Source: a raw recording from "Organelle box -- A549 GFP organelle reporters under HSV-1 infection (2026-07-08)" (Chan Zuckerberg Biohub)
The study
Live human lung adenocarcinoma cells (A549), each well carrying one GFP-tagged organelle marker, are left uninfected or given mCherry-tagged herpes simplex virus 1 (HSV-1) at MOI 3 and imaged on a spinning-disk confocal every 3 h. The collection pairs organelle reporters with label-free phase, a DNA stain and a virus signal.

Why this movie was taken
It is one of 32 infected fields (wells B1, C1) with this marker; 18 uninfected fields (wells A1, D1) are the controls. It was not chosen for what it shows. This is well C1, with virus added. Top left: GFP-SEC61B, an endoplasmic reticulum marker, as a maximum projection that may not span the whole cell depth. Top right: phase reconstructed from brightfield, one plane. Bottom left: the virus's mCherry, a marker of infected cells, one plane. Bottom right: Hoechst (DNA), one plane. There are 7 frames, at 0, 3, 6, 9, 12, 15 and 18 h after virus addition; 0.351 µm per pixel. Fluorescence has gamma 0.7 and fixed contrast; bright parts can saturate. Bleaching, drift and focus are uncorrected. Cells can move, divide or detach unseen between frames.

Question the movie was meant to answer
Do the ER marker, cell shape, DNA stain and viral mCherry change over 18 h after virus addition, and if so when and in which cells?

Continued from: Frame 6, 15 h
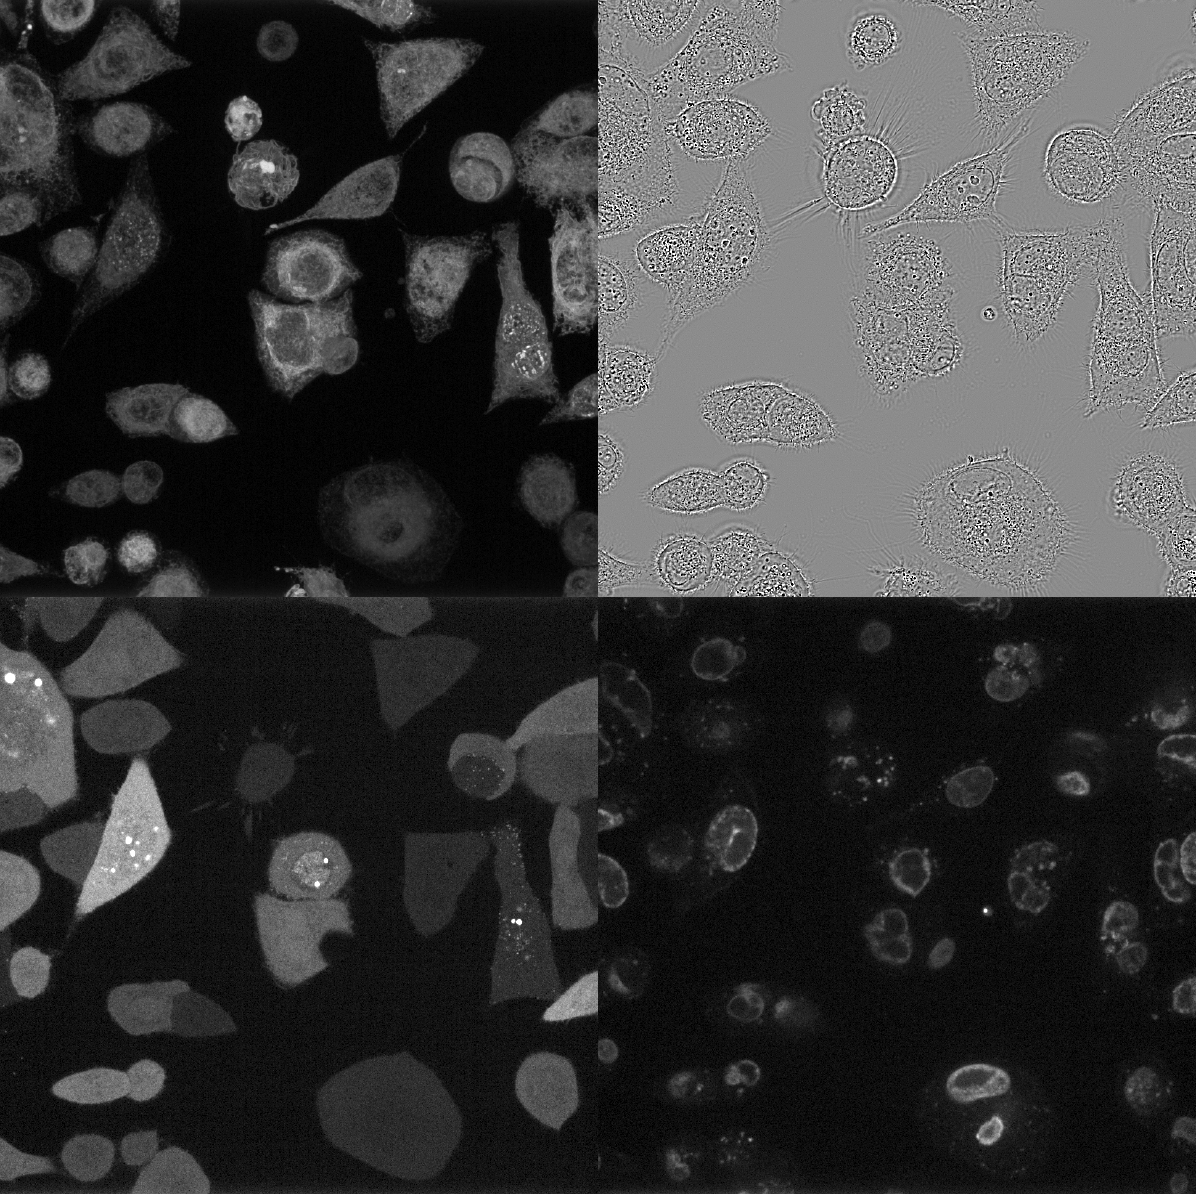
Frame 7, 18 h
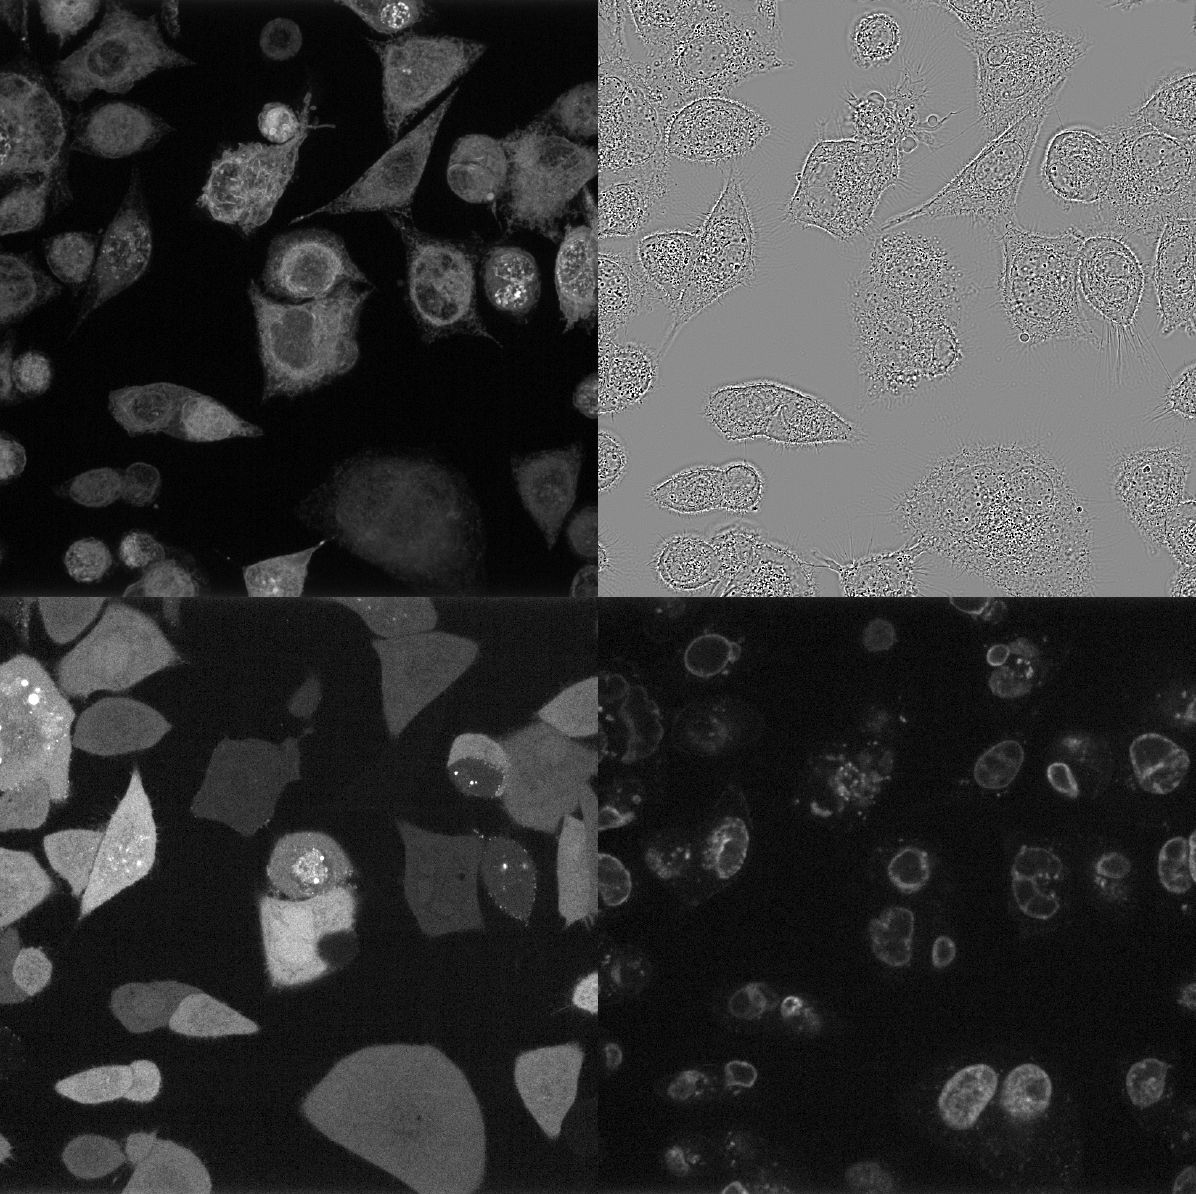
Infected cells are accumulating more viral product at their own pace, and most remain attached. In the pair with the sharp mCherry boundary, the initially dimmer partner has overtaken its neighbour while the boundary holds, so these are probably two unfused cells expressing viral genes independently. The central cell's lower partner has brightened further, while the central cell's granular mCherry remains concentrated in its nucleus. The small cell nestled against that lower partner has turned from a filled nucleus to a DNA rim as its own mCherry became clear.

The giant cell has spread and brightened. Its nuclei now appear similar in size, with mottled DNA inside their rims, so the shrunken nucleus I described was probably a focal-plane effect and full margination was overstated.

The collapsed two-nucleus body has re-spread with coarse, stranded ER, so its rounding was reversible, although no intact nuclear outline is visible in this plane. The fused right-hand body has instead contracted into an oval trailing retraction fibres, its SEC61B in two bright patches over its nuclei. Similar bodies now lie over nuclei of cells at the upper and right margins, so this ER or nuclear-membrane change does not require rounding.

The nearby spindle cell has become faintly mCherry-positive, its nucleus still DNA-filled. Only the small rounded cell beside the collapsed body stays dark; it may be uninfected or below detection.

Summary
HSV-1 expresses its genes in the nucleus and makes its glycoproteins at the ER, so infection should affect both compartments. At 0 h these A549 cells are mostly spread, with lacy SEC61B-marked ER and DNA-filled nuclei. Many contract by 6 h, when mCherry is first detectable in a few cells. Expression strengthens by 9 h, and Hoechst forms rims around DNA-poor interiors in several positive cells, as expected if viral replication compartments displace chromatin [PMC6832731]. Most cells are positive by 12 h, the giant cell by 15 h and a late spindle cell faintly by 18 h. These staggered onsets could reflect different rates of genome activation or later cell-to-cell spread.

Some cells hold mCherry puncta from 9 h, and one concentrates granular mCherry in its nucleus by 15 h. At 15–18 h SEC61B gathers into bright bodies over several nuclei. Rounding is often reversible: one collapsed, positive body re-spreads at 18 h. Most cells remain attached, and a small rounded cell stays negative.

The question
Largely answered, with limits on cause in single cells. mCherry is undetectable at 0–3 h; positive cells make up about 4% of cell area at 6 h, 20% at 9 h, 75% at 12 h and 90% at 15–18 h. Shape changes first: cells cover 66% of the field at 0 h, 50% at 6 h and 38% at 18 h. Two other infected fields also contract, whereas three uninfected fields gain cover, so contraction goes with virus addition although it precedes the reporter. Nuclei brighter at the rim than the core appear from 9 h and reach about a third here by 18 h; uninfected fields show almost none. Hoechst roughly halves by 6 h in infected fields and falls less in controls, but one plane cannot exclude focus shifts. SEC61B falls about 28%, against 12–25% in controls, so much of its dimming is not viral. Its bright clusters over nuclei recur in both other infected fields at 15–18 h and are not seen over control nuclei.

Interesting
1. SEC61B bodies over nuclei may be remodelled nuclear membrane. HSV-1's nuclear egress complex reorganises the lamina into intranuclear protrusions in other work [PMC12548478]. ER lying above the nucleus would look alike in projection. Moderate confidence that it is infection-linked, low for its identity; test with z-stacks, lamin staining and an egress-defective virus.

2. Neighbours may fuse. Two upper cells became one body, as did a triangular cell and its spindle neighbour by 12 h and a right-hand pair by 15 h, whereas another pair keeps a sharp mCherry boundary. Differences in surface glycoprotein could explain this. Low to moderate confidence, since overlap can mimic fusion. Mix cells carrying two cytoplasmic dyes, and use gB-null virus.

3. A rounded right-hand body has a cell-within-a-cell SEC61B outline from 12 h, and at 15–18 h a bright mCherry crescent around a dimmer, punctate region, with two Hoechst profiles. Engulfment resembling entosis, in which the outer nucleus becomes a crescent [PMC10907354], or simple overlap would fit. Low to moderate confidence; test with a membrane dye, z-stacks and ROCK inhibition.

